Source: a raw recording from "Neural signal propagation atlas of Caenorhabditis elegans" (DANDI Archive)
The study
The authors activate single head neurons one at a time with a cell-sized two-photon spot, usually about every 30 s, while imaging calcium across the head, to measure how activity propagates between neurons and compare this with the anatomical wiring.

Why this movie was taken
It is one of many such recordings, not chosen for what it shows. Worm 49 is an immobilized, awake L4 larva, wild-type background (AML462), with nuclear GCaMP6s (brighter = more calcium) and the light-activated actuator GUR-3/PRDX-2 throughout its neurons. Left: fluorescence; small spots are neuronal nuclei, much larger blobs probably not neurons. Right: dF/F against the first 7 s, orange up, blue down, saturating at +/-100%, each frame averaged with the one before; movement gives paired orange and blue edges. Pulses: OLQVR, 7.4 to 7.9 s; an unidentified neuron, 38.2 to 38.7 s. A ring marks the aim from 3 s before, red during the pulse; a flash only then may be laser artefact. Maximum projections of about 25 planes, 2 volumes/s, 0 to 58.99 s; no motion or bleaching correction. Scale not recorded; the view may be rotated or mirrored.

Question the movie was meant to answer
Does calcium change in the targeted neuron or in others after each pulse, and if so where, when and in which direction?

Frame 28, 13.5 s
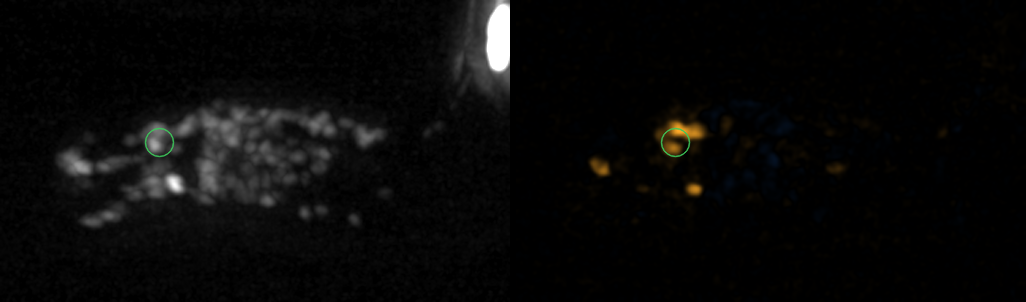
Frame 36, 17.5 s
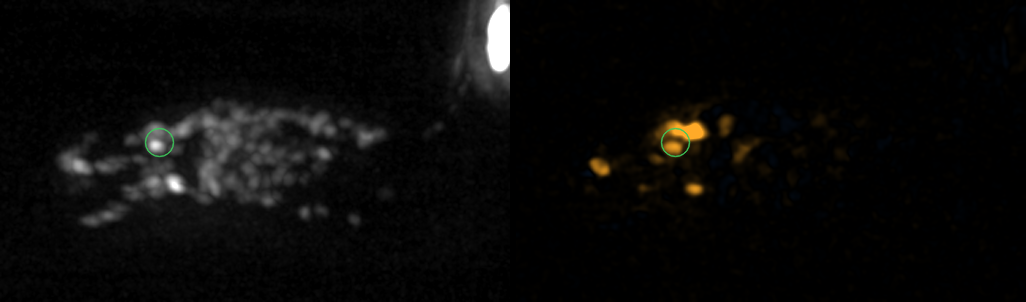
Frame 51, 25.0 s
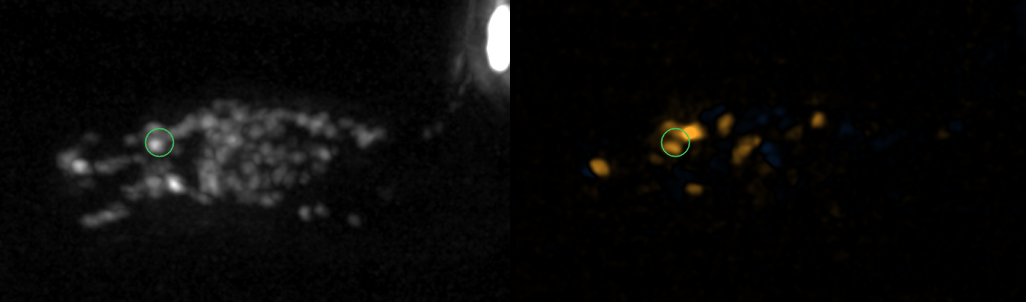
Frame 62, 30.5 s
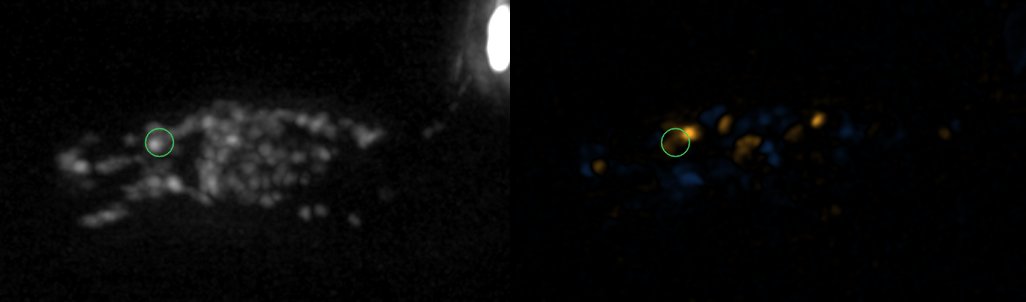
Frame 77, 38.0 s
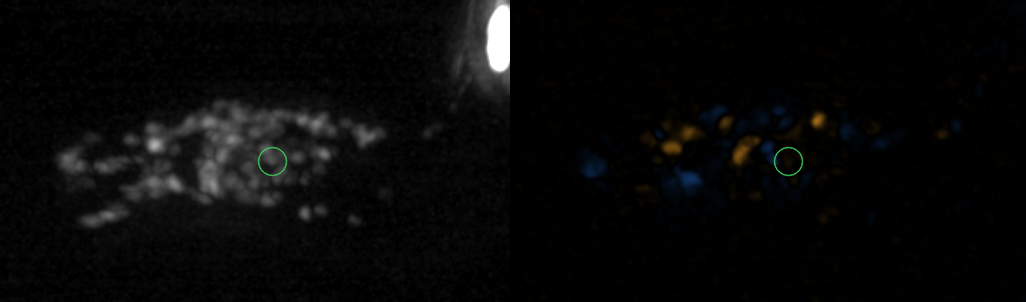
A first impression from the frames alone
After both pulses the strongest responders are the cell bodies physically next to the target, recruited one after another over seconds. Seen: after OLQVR, the bordering cells and posterior neighbour outgrow the target. After the second pulse, the nose-side neighbour, a second nearby nucleus and the cell between it and the target do the same. Known: C. elegans synapses lie mostly in the neuropil, so cell-body proximity need not predict wiring, and GUR-3/PRDX-2 is linked to hydrogen peroxide sensing. Inference: local spread over seconds could come from scattered or out-of-focus light, from peroxide diffusing to neighbours that also carry the actuator, or from real coupling between neighbours. More distant cells also respond, so proximity is not the whole story.

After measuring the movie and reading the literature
Some neighbours light up, but not in outward order
After two laser pulses in one worm, 7 of 13 close neighbours of the aimed neurons brightened over seconds, some more in relative terms than the target, but not in order of distance; in four other worms only 6 of 37 close neighbours did so, and the cause is untested.

What came out against the claim comes first. Cells do not switch on in order of distance: over 14 timed cells in this movie the delay shows no trend (r = 0.04), nor over 15 in the others (r = -0.06), though the same test always finds a synthetic slow front. The strongest non-target cell lay within 20 raw pixels of the aim in both pulses here but in only 3 of 8 elsewhere. The test the idea most needs, distance weighed against wiring, could not be run, because no responder is identified in this clip.

What is seen is narrower. In this worm 7 of 13 close neighbours brightened over seconds, none did so near the other pulse's aim, and at a sham time no near cell did in any of five movies (0 of 25, against 9 of 25 after the real second pulse). In relative terms some outgrew the target: 1.33 and 2.24 against 1.03 after OLQVR, and 2.73 and 3.03 against 1.33 after the second pulse. In counts OLQVR itself gained most in pulse 1.

The order is mixed. After OLQVR the target leads and the dorsal neighbour follows, as the first reader would expect, but cells 28 and 52 pixels away precede the posterior neighbour at 16. After the second pulse, cells at 39 and 16 pixels lead and the target lags by about 3 s.

The cause is untested. I favour propagation through a locally coupled circuit (about 50%): OLQ cells are coupled through RIH to other head mechanoreceptors (PMC3145979). Stray light or a mis-aim is a serious rival (about 28%): the leading neighbours hardly flash, but cells at 8-12 pixels do, and a depth projection can hide an error in depth or a process crossing the spot. Spatially clustered activity also remains: with other responders taken as pseudo-aims, 7 near cells against 4.0 expected is unexceptional (p = 0.11). Peroxide spread is chemically conceivable (PMC9521893), but nothing in the timing supports it, and a fast front was not tested.

In four other worms, 6 of 37 near cells responded, more than shuffling predicts (1.4), but 4 of 51 at 10-25 pixels is inconclusive (p = 0.10).

The authors raised this worry themselves: their Methods say most close neighbours do not respond, citing Extended Data Fig. 2i, which I could not see. My 37 of 50 silent near cells agree. What is left is one movie with more local responders than the other four, single trials, not a new rule.

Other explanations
1. Off-target light, wrong depth, or a process crossing the spot (about 28%). For: pulse 2 leaders rise about 3 s before the aimed nucleus; cells at 8-12 px do brighten in the pulse frame (0.33-1.54); depth is lost in projection; the near excess fades outside 10 px in other movies. Against: the strongest neighbours (10, 16, 16 px) barely flash; the paper's photobleaching and 4 µm axial tests. A flash reports GCaMP excitation, not actuator activation, so this is not decisive.
2. Spontaneous or spatially clustered activity (about 14%). For: using other responders as pseudo-aims, the main near count (7 against 4.0 expected) is not exceptional, p = 0.11 (others p = 0.25, all p = 0.04); local mean response is only at the 73rd and 65th percentile. Against: sham 0/25, no overlap between pulses in main, and random pseudo-aims p = 0.007.
3. Diffusing peroxide or another local signal (about 5%). For: H2O2 is proposed to cross the membrane to PRDX-2 (PMC9521893). Against: no distance-ordered delay; 37 of 50 near cells silent. Scavenging or single-cell actuator tests cannot be run here.
4. Bleed-through of target light (about 3% for the named cells; likelier for spots within about 6-9 px). Against: different time courses and larger amplitudes.

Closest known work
Nearest: PMC10632145 (opened). Same data; tests close neighbours and finds most silent. Left as new: only a single-movie case where 7 of 13 near cells respond, with a delay-against-distance check.
PMC3145979 (opened): OLQ, FLP, CEP, RIH and ADF gap-junction hub; same target class; nose touch, not single-cell light.
PMC9521893 (opened): proposes H2O2 crosses the membrane to PRDX-2 then GUR-3/LITE-1; bath H2O2, not cell-to-cell spread.
PMC11228852 TWISP (passages opened): soma illumination of GUR-3/PRDX-2 is convenient for avoiding neighbours; no peroxide-spread test found there.
PMC4408612: tried, not in the open collection. PMC3675673, PMC7615469, PMC5215746: search hits, not opened.

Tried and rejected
Tests the claim needs. Run: near count against shuffled nuclei (main 7/13 against 1.8, p = 0.0002; others 6/37 against 1.4, p = 0.0016); stricter rings, others: 8-20 px 4/34 against 1.2, p = 0.03; 10-25 px 4/51 against 1.8, p = 0.10; 12-30 px 4/68 against 2.0, p = 0.12; with a 0.5 dF/F threshold, 10-25 px 3/51, p = 0.04, and 12-30 px 2/68, p = 0.21; pseudo-aims keeping spatial clustering: any nucleus, main p = 0.007, others p = 0.025; other responders, main p = 0.11, others p = 0.25; aim swap; sham time; delay against distance with synthetic positive control. Shuffles treat nuclei as independent; the 20 px cut and thresholds were my choice.
Not runnable: distance with wiring (no identities), off-nucleus aim, single-cell actuator, scavenging, depth.
Projection and display: maximum projection can merge nuclei at different depths, make distant cells look adjacent, hide depth error and mix cells within about 9 px; 3-plane smoothing adds axial mixing. The dF/F panel averages two frames; I used the left panel, so that does not affect my timing, but 0.5 s sampling does. A one-minute excerpt with one trial per target cannot show reliability. None of these makes the late rises themselves; drift and flash are rejected as their cause.
Literature searches found no soma-distance regression or peroxide spillover with this actuator.

